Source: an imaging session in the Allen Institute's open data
# Somatostatin cells in V1 single out one kind of motion conflict

When a whole screen of dots streamed backward past this mouse, the somatostatin (Sst) interneurons at one site in its primary visual cortex responded weakly. When a small patch of those dots moved forward against the stream, the cells responded four times as strongly. The reverse arrangement, a backward patch in a forward stream, added nothing, although the two motions disagreed just as much.

Sst cells are usually described as summing activity over a wide area and returning it as inhibition, so that large, uniform stimuli recruit them best. In this session many did something more particular. Some preferred a lone patch to a full screen. Those in one higher area responded to gratings but hardly at all to dots, and those in another favoured dots that all moved together. And the largest response of V1's Sst cells came when the screen simply went black.

## The cells and the experiment

Sst cells inhibit the dendrites of pyramidal neurons. They are driven largely by nearby pyramidal neurons, through synapses that strengthen during sustained firing, and they are inhibited by another class of interneuron, the VIP cells. Earlier work proposed that they produce surround suppression, the weakening of a pyramidal cell's response as a stimulus grows (Adesnik et al., 2012). Later work found that Sst cells can be size-tuned themselves (Dipoppa et al., 2018).

In this Allen Institute OpenScope session, a four-month-old male mouse watched a screen for 69 minutes, head-fixed but free to run, with no task. Calcium signals were imaged at two depths, between 147 and 293 µm, at one site in each of four visual areas. Discounting copies of cells whose signal leaked into the other depth, there were 141 cell bodies: 25 in primary visual cortex (V1), 26 in the lateromedial area (LM), 49 in the posteromedial area (PM) and 41 in the rostrolateral area (RL).

The mouse saw small gratings that mapped receptive fields, then two minutes each of full-screen gratings, grey and black. Then came 2,024 one-second displays of bright dots on black. Dots filled the screen, or only a central patch roughly 25° across, or both patch and background with different directions. On most trials either all the dots or 60% of them moved coherently; on a few, none did. "Backward" here means front to back, as the world moves during running, assuming the standard screen placement.

Responses are given as percentage rises in fluorescence (ΔF/F), averaged over an area's cells unless stated otherwise. All measurements come from this one mouse.

## V1 responds to a patch moving against backward flow

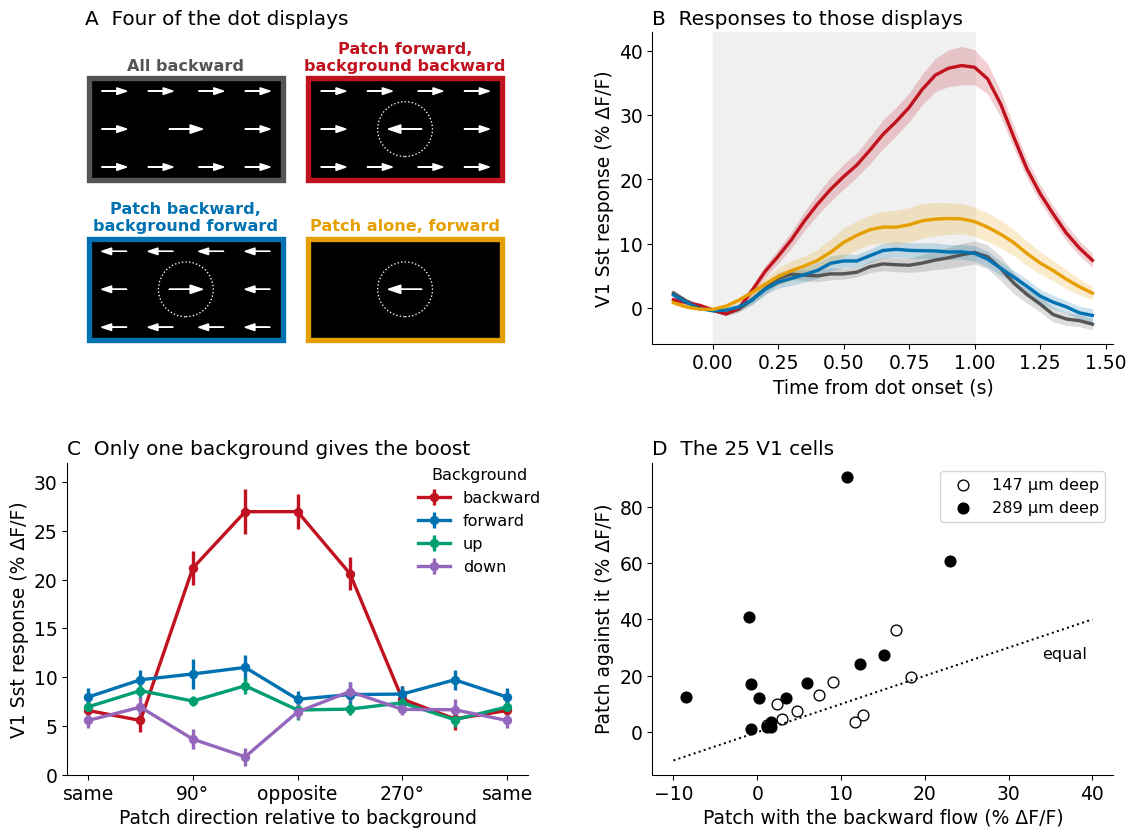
With fully coherent dots, uniform backward flow raised V1 Sst fluorescence by 6.6%. Reversing the central patch raised it by 27.0% (22 trials each; bands and bars in the figures are standard errors). The same forward patch without a background gave 11.3%, so the combination exceeded the sum of the two simpler displays. Eight cells did so individually. The most striking gave 1% to the flow, 17% to the patch and 145% to both together.

On the other three backgrounds, reversing the patch changed the response by less than one percentage point. On the backward background, tuning was broad, and an upward patch also worked (21%), though a downward one did not (8%). Coherence mattered: at 60% coherence the opposed patch gave only 12.8%.

Pooling both coherences and neighbouring directions, as in panel D, opposed patches gave 17.8% and aligned patches 6.1%. Fourteen of the 25 cells were significantly boosted and one was reduced. The boosted cells included 10 of 14 in the deeper plane and 4 of 11 in the upper one. The extra response built slowly, reaching half its peak at about 0.5 s, against 0.25 s for the response to aligned motion.

Behaviour does not explain it. The boost was present when the mouse was still (16.2% against 3.5%), on trials without rapid eye movements, and in both halves of the dot sequence. It survived removing the three strongest cells, which halved it, and subtracting all the glow of the surrounding tissue. The mouse did react to the background: if already running, it reached 17 cm/s just after forward flow and slowed to 9 cm/s just after backward flow. But reversing the patch left its speed unchanged and its pupil nearly so.

## Why this conflict is preferred remains open

One possibility is that the circuit is built to notice objects that move against the flow produced by running, although the boost in a still mouse shows that it needs no running signal. Another is geometrical. The V1 receptive fields were centred about 13° in front of the patch's centre, close to its front edge. At that edge, a forward patch and a backward background collide. In the reverse arrangement they pull apart. The cells might therefore respond to converging motion.

Geometry makes a prediction: a cell should prefer patch dots that head toward its own side of the patch. Among 22 V1 and LM cells with a mapped receptive field and a clear preference, 17 leaned that way. But about 15 did so when receptive fields were shuffled among cells, because most looked at the front half of the display and most preferred forward patches. That count cannot separate the two ideas.

Other observations are awkward for geometry. The most strongly boosted V1 cell looked at the middle of the patch. The boost changed little with the direction of gaze. And two LM cells that looked at the rear edge gained nothing from the reverse arrangement, which makes the streams collide there. LM is an imperfect test, however, because it behaved differently: only 4 of its 26 cells shared the V1 boost, while 11 responded less when the patch opposed an upward background.

A plausible mechanism, untested here, is that some pyramidal cells fire persistently to this pairing of motions, and their strengthening synapses recruit Sst cells over several hundred milliseconds. This would not be a general detector of moving figures. That limit fits the finding that mice are poor at separating figure from ground by opposed motion alone (Luongo et al., 2023).

## Patch cells and wide-field cells

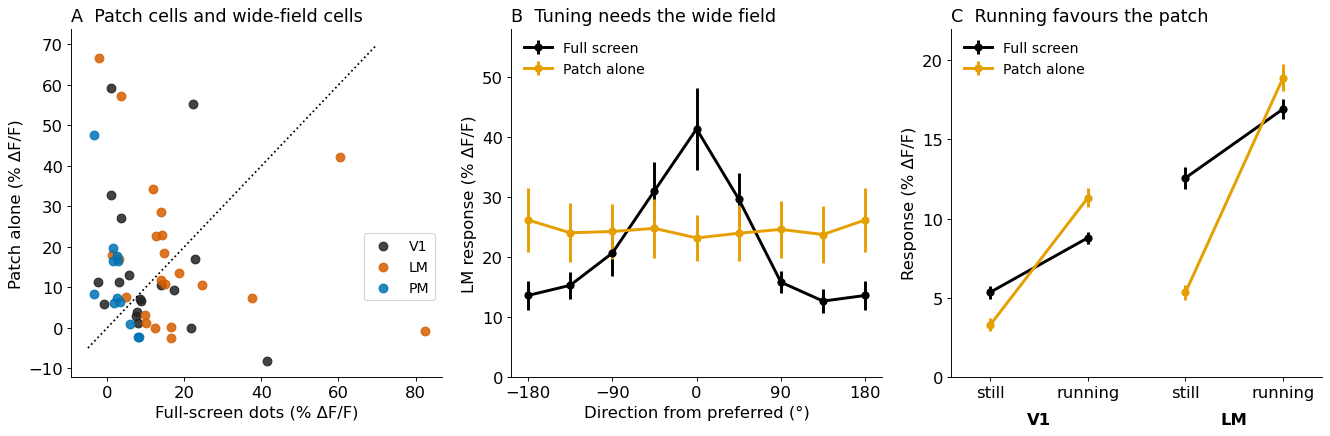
Of 52 cells in V1, LM and PM that responded to dots averaged over all directions, 22 responded at least twice as strongly to the lone patch as to the full screen. Fifteen showed the opposite preference, and the rest lay between. In V1 and LM these preferences were stable from the first half of the dot sequence to the second (correlation 0.92). They depended on behaviour, however: only 12 of the 22 patch cells kept their twofold preference at rest.

Patch cells did not simply dislike large stimuli. Their median response to full-screen gratings was 39%, compared with 8% for wide-field cells. What failed to drive them was a large field of dots. They may pool pyramidal cells that need an edge or a compact shape, and that are suppressed by uniform texture. The lone patch also left the screen much darker, so size and overall brightness cannot be separated.

Patch cells also fluctuated together. With the effects of stimulus, running, pupil and gaze removed, two patch cells in the same area had a trial-to-trial correlation of 0.14, against 0.07 for a patch cell paired with a wide-field cell. Across areas the figures were 0.06 and 0.03. Position mattered too: V1 and LM cells with receptive fields less than 12° apart correlated at 0.11, and those more than 24° apart at 0.03. These differences nearly vanished on the blank grey screen, so much of the shared input may be visual, such as trial-to-trial changes in the random dot pattern.

## Direction tuning appears with the wide field

With full-screen dots, 54 of the 141 cells were tuned for the direction or axis of motion, including 20 of the 26 in LM. On trials not used to pick their preference, responsive LM cells gave 41% for their best direction and 14% for its opposite. Their tuning had much the same shape during running and rest.

With the lone patch, and the same number of trials, no cell passed the same test. This was not for lack of a response: patch-responsive LM cells gave about 24% whichever way the dots moved. Of 18 V1 and LM cells that responded to both displays, 16 were tuned with the full screen and none with the patch.

Sst cells therefore reported that a patch had appeared, but carried detectable information about its direction only when a background surrounded it. Their direction tuning may come from pooling weakly biased inputs over a large region. The patch, which held only about 14 dots, may have offered more flicker than motion: it drove V1 and LM just as well with no coherent motion at all.

## Running favours the patch

The mouse ran on 65% of dot trials and was still on 27%. In the last half hour, when the two states alternated, running raised V1's response to the full screen from 5.4% to 8.8%, and its response to the patch from 3.3% to 11.3%. In LM the full-screen response rose from 12.6% to 16.9%, and the patch response from 5.3% to 18.9%. Both populations thus preferred the full screen at rest and leaned toward the patch during running.

That running strengthens Sst visual responses is known (Pakan et al., 2016). With gratings, however, it favoured large stimuli over ones much smaller than this patch (Dipoppa et al., 2018).

Part of the explanation may lie in the eye. The resting mouse held its gaze in a different position, which would shift a small patch across receptive fields while leaving a full screen much the same. On the few trials with similar gaze, running multiplied V1's patch response by anything from 1.0 to 2.4, depending on how gaze was matched, against about 1.4 for screen-filling displays. In LM a difference consistently remained, about 1.9 against 1.3. A true change in how the circuit weighs small stimuli is therefore better supported in LM than in V1.

## RL barely responds to dots, and PM favours coherent flow

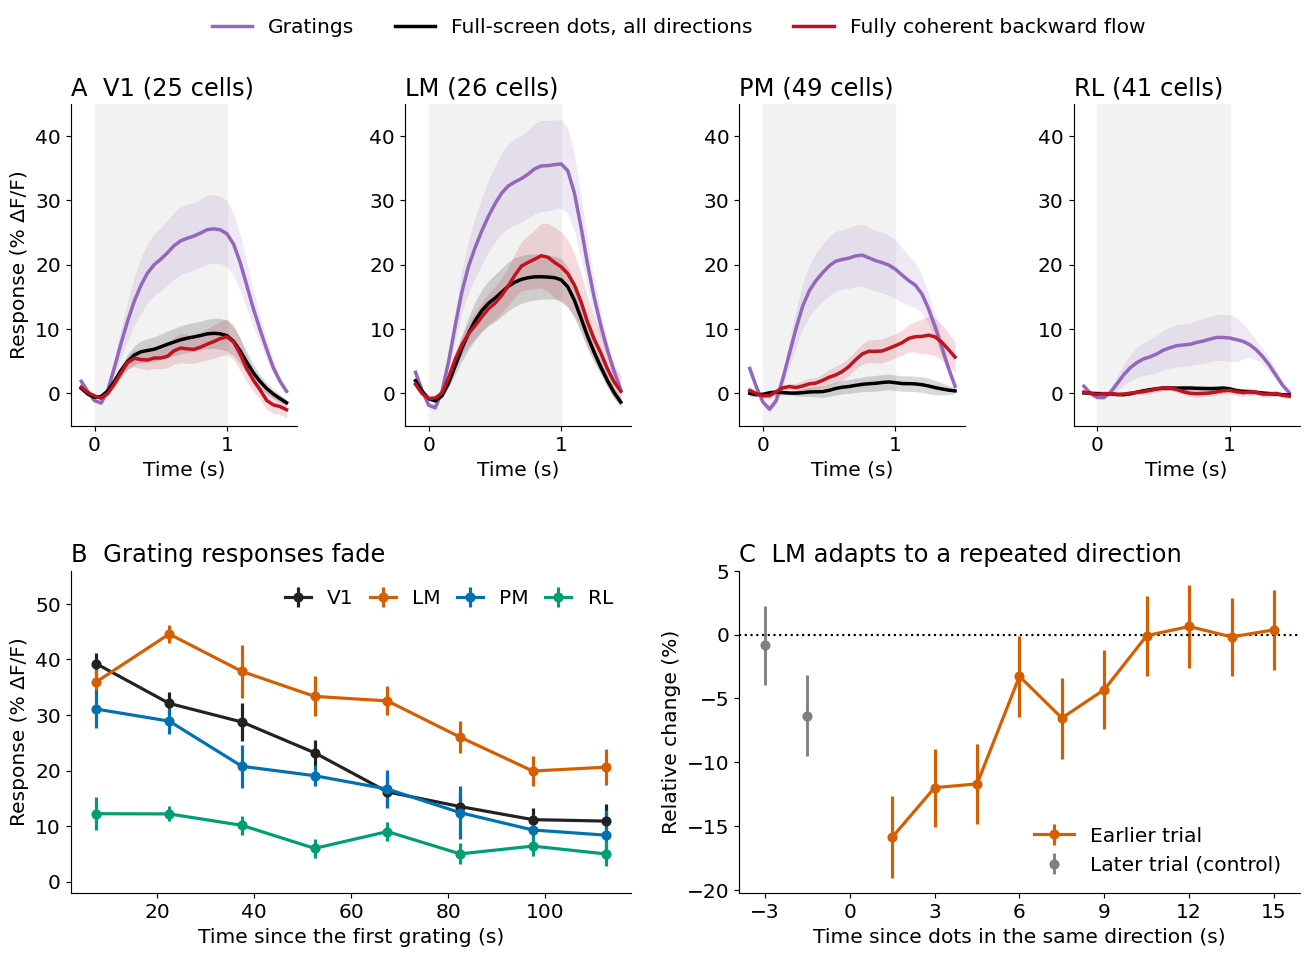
Full-screen gratings drove most Sst cells everywhere: 17 of 25 in V1, 24 of 26 in LM, 36 of 49 in PM and 23 of 41 in RL. Full-screen dots, averaged over directions and coherences, drove 12 and 17 cells in V1 and LM, but only 3 in PM and 2 in RL, counting reliable responses above 5%. PM's mean response was 19% for gratings and 1% for dots, about the size of the correction for stray screen light.

In PM that average hid selective cells. Fully coherent, screen-filling flow drove 26 of the 49 in at least one direction, and 22 on trials without rapid eye movements. The same test found just one cell in RL. Backward flow worked best, recruiting 18 PM cells and slowly raising the population by about 4%. Across directions, PM gave 2.2% to fully coherent displays and nothing at 60% coherence. V1 and LM, by contrast, responded on average as strongly to incoherent dots as to coherent ones.

Receptive fields in PM and RL lay below and to either side of the patch, but that cannot explain weak responses to the whole screen. Nor can slow loss of signal, because the gap was already there between the last gratings and the first dots, four minutes later.

These two areas also held the only cells that clearly responded to the end of a grating. Four PM cells and one or two RL cells peaked 0.25 to 0.3 s after it vanished.

Excitatory populations in the mouse's dorsal visual areas, including PM, are sensitive to the coherence of dots (Sit and Goard, 2020), and PM's Sst cells may inherit that property from their neighbours. The stronger grating responses could mean that Sst cells in PM and RL need the concentrated activity that long, aligned contours produce. The gratings also differed in brightness and speed, however, and the single dot speed may have suited these areas poorly.

## Recent stimuli weaken the response

Over two minutes of gratings, with differences in direction allowed for, V1's response fell from 36% in the first twenty presentations to 11% in the last twenty. LM fell from 40% to 20%, PM from 30% to 9%, and RL from 12% to 6%. The mouse also slowed down, but on running trials alone V1 still fell from 36% to 17%, and LM from 40% to 24%. Adaptation and falling arousal probably both contributed.

During the dots, LM carried a briefer memory that was specific to direction. If the previous wide display had moved the same way, the response was 16% smaller than usual. A match two or three trials back cost about 12%, and the effect was gone after about ten seconds, far longer than the calcium signal lasts. V1 showed only an uncertain trend. The simplest account is that the direction-selective cells feeding LM's Sst cells adapt.

One apparent memory had a duller likely cause. During running, PM responded about three times as strongly to a lone patch that followed another lone patch. But the dark preceding trial had widened the pupil by about 40%, and pupil size accounted for much of the difference.

## A black screen excites V1, then bursts follow eye movements

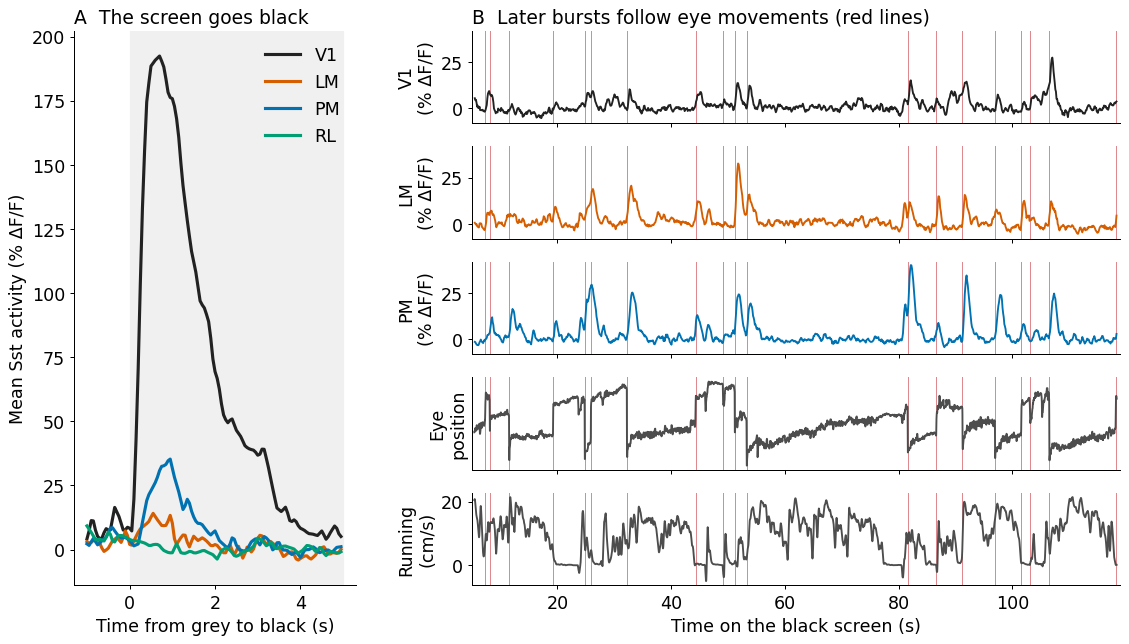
When the grey screen turned black, V1's Sst population rose to 193% within 0.7 s, twice its peak at any other moment of the session. Seventeen of the 25 cells took part, and the surge was over in about four seconds. At most 3 cells in LM, about 10 in PM and none in RL responded. This happened just once, shortly after the mouse had moved its eyes and begun to run, so its size and cause are uncertain. But a movement of the brain or a general startle should not have spared RL and most of LM, which were imaged at the same time. Sudden dimming may drive V1 hard through the retina's OFF pathway. The smaller dimming at the end of each dot display produced no such surge, so the size of the step, the long exposure before it or its novelty may matter.

For the rest of the black period, the cells were mostly quiet, apart from bursts about a second long shared by V1, LM and PM. Fourteen of the 15 bursts peaked within 1.2 s after a saccade, a rapid eye movement, although such windows covered only 19% of the time. The average saccade was followed by a rise of 6% in V1, 8% in LM, 10% in PM and under 2% in RL. In all, 53 cells were excited and two were suppressed. Saccades often accompanied starting or stopping, but equally large changes in running speed without a saccade produced no response.

V1 is known to receive a non-visual saccade signal from the pulvinar nucleus of the thalamus (Miura and Scanziani, 2022), and these bursts could be its effect on Sst cells. However, saccades on the grey screen gave only 1 to 3%. A black monitor still glows faintly, and a dilated eye sweeping across its edges might see enough to drive the cells.

## What this suggests about the circuit

In this mouse, the amount of moving stimulus on the screen was a poor guide to Sst activity. Recruitment depended on how motions were combined, on whether the pattern was made of stripes or dots, on the site, and on what the eye had just done. With one site per area, differences between areas could partly reflect where each site looked. Pyramidal cells were not recorded, so the effect of this inhibition is a guess: it may restrain dendrites just where and when local excitation is most concentrated. The most direct next test would be to move the patch so that its rear edge falls on the same V1 cells. If they respond to converging motion, their preferred combination should reverse. If they respond to objects moving against backward flow, it should stay the same.

